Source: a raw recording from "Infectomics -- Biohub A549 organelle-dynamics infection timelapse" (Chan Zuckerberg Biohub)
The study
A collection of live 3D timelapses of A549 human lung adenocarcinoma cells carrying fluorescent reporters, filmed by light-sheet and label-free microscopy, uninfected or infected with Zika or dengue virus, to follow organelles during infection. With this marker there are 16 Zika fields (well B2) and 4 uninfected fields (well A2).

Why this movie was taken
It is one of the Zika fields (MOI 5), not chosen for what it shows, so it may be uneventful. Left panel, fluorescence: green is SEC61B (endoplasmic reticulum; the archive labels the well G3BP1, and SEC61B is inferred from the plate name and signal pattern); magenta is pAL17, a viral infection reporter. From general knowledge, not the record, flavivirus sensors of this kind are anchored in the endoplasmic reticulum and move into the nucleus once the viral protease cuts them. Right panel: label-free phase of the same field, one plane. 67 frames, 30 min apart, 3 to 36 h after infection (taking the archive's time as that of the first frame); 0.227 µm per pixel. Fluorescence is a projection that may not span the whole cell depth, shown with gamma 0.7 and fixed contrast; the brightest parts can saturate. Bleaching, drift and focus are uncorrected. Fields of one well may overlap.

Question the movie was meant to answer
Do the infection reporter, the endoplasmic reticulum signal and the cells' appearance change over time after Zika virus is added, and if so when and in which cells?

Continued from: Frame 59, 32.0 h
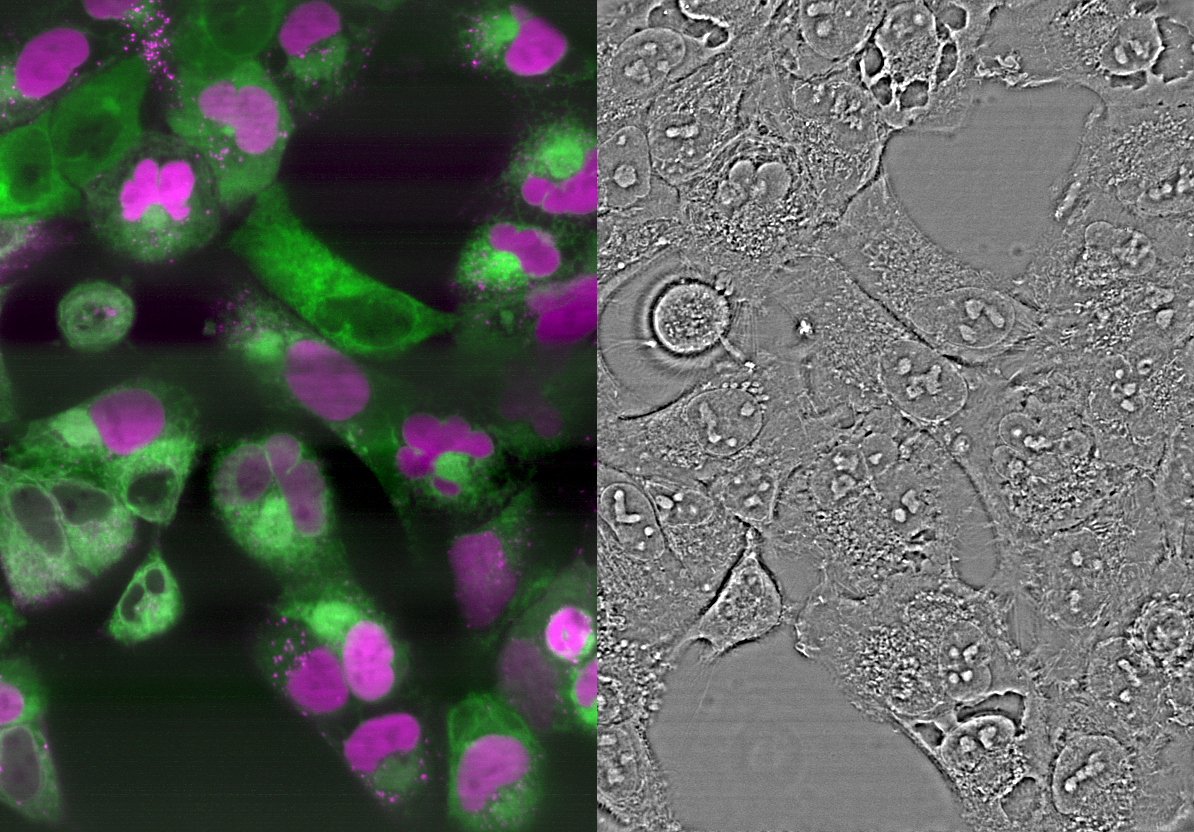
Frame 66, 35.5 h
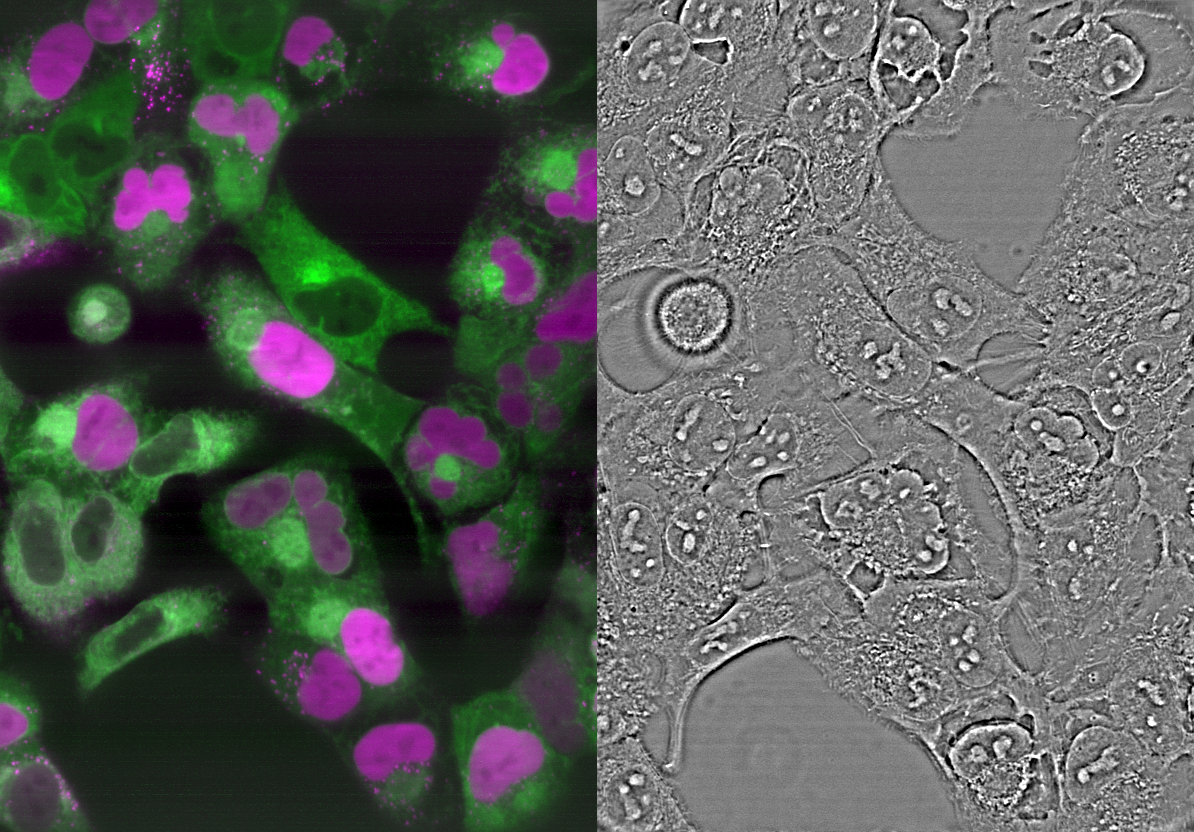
The prolonged mitosis now probably ends in failure rather than division. The large SEC61B-rich cell remains one round body about 8 h after its nucleus broke up. It has shrunk steadily, from about 20 µm across just after rounding to about 14 µm, and from 35.0 h SEC61B condenses into a dense mass while few pAL17 puncta remain, suggesting early death or mitotic slippage; no fragmentation is visible.

Several pAL17-rich cells contract. Cells beside both gaps, at the upper right and in the upper-left lobed group draw in amid dark-bordered spaces. The multinucleate cell joins them by 35.0 h, its cytoplasm pulling in around the nuclei, as its ER compacts into a ball and its nuclear pAL17 continues the rise begun at about 26 h. This is consistent with infection damage, although ordinary detachment remains possible.

The oval cell's nuclear pAL17 is back at the display ceiling by 32.5 h. The SEC61B-rich cell below the upper gap forms a bright ER focus by its nucleus between 34.0 and 35.0 h; it shows no pAL17, so its dark nucleus says nothing about infection.

The spindle-shaped cell's daughters lose their tether and remain pAL17-poor; the lower nucleus now looks single, so its compartments were probably transient lobes.

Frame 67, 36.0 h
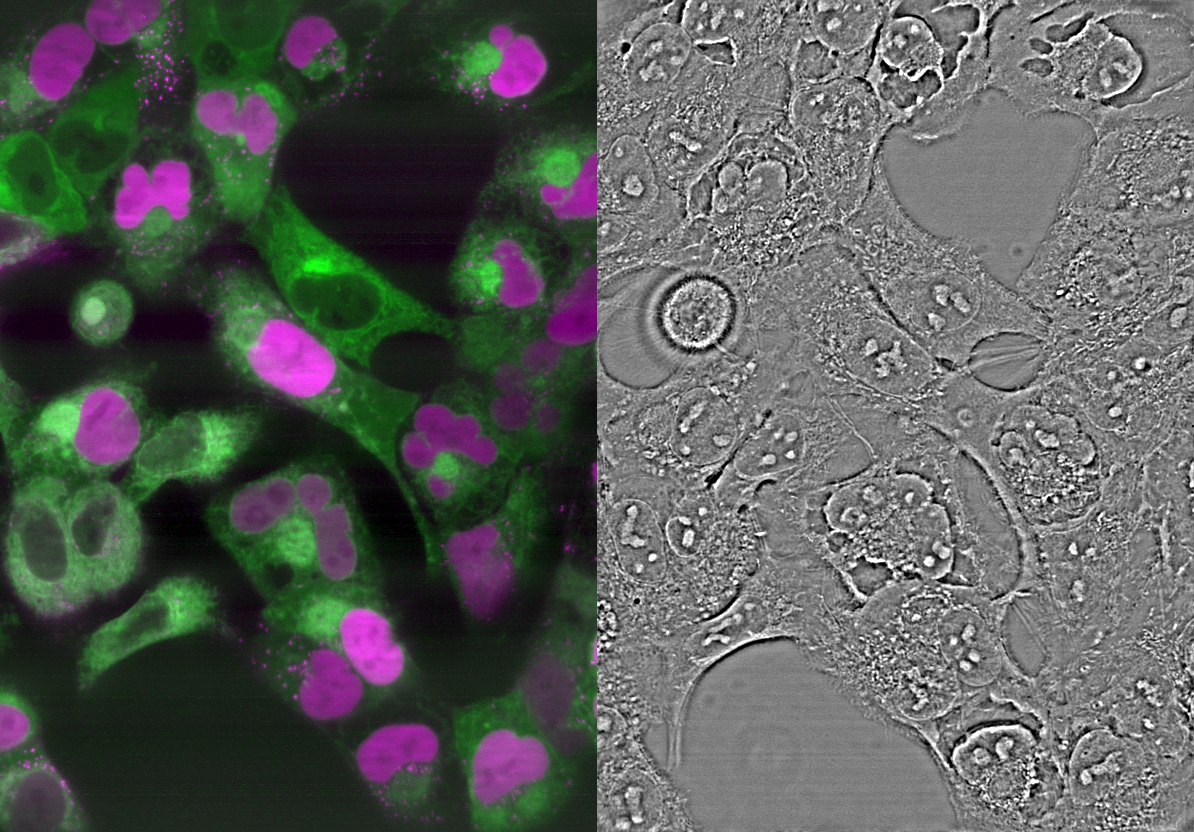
The system changes little in this last half hour, so the mixed infection state persists. The stalled mitotic cell stays round after about 8.5 h, its dense SEC61B mass now off-centre and a few faint pAL17 puncta still visible. Without nuclear re-formation or fragmentation, death and slippage both remain open. In the upper-right pAL17-rich cell the dark-bordered spaces enlarge, and the multinucleate cell stays drawn in around its ER ball and lobed nuclei, consistent with continued contraction or loss of adhesion.

The ER focus of the SEC61B-rich cell below the upper gap flattens into a bar beside its nucleus. Because that cell shows no pAL17, its ER change may mark a late infection that the reporter cannot confirm.

Over the movie, most cells that carry clear reporter, above all the oval-nucleus cell, gain lasting nuclear pAL17 from about 15 to 18 h, often with perinuclear ER masses; contraction comes late, after about 30 h. In two uninfected fields nuclear pAL17 fades over the same hours and no such ER masses form. That makes infection the likely cause of both changes, with viral protease cleavage the probable route, while early baseline signal, re-import after mitosis and lobed nuclei are not signs of infection by themselves.

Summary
Zika translates and cuts its polyprotein at the host ER. If pAL17 is ER-anchored, the viral protease should release it into the nucleus. At 3 h these A549 cells were spread; pAL17 followed the ER and nuclear rims, formed puncta, and was already diffuse in some nuclei. Up to about 14 h no nucleus made a convincing switch, and three cells in view divided in under about 2 h, with nuclear pAL17 sometimes returning by probable re-import. From about 15 to 18 h, most interphase cells with clear reporter gained lasting nuclear pAL17, often with SEC61B gathered beside or between nuclear lobes. One division failed by about 25 h, leaving a multinucleate cell whose nuclei then gained pAL17. At 28 h a strongly pAL17-positive cell entered mitosis and divided by about 30.5 h, while a pAL17-poor cell that rounded at 27.5 h never cleaved. After about 30 h some pAL17-rich cells contracted, but most stayed attached with visible nucleoli.

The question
Largely yes. The area where pAL17 outshines SEC61B rose from about 2.6% of the field at 12 h to 10.7% at 36 h, and fell to 0.2% in two uninfected fields imaged identically. Nuclear pAL17 rises within tracked cells, most in the oval-nucleus cell right of centre, then the upper-left lobed cell, its sister beside the upper gap, the narrow central cell and the lower-gap cells. Compact perinuclear SEC61B masses appear from about 14 to 16 h and were not seen in those uninfected fields; they also form in cells without reporter, so a dark nucleus there does not mean uninfected. A few reporter-carrying cells, such as the large central ones, stayed negative. Contraction comes late and in a minority. With one well per condition and no virus stain, infection as cause is likely, and protease cleavage probable but not shown.

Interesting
1. ER gathering may be the earlier or broader infection sign: masses form beside nuclei before or with the pAL17 rise, and in reporter-silent cells. Flaviviruses concentrate host ER into perinuclear replication compartments (PMC10754076), and Zika forms a toroidal viroplasm with microtubules at its core (PMC8699624). Sure of the masses, fairly sure of the link to infection. Test with double-stranded RNA and NS3 stains and electron microscopy.

2. A strongly pAL17-positive cell completed mitosis, yet one pAL17-poor cell failed cytokinesis and another stalled for about 8.5 h. Zika causes mitotic abnormalities in neural progenitors (PMC5180086), but cells in the uninfected fields also stayed round for hours, one at a field edge for about 7.5 h. Sure of the events; a viral cause is unsupported here. Compare mitotic duration across all fields.

3. Cytoplasmic pAL17 puncta become sparse as nuclei fill, but bright puncta also fall by more than half from their early peak in uninfected fields. Bleaching or turnover explains most of the loss, so it should not be read as reporter moving into nuclei. Lobed nuclei likewise arise after divisions and occur without virus. Test with a non-cleavable reporter.

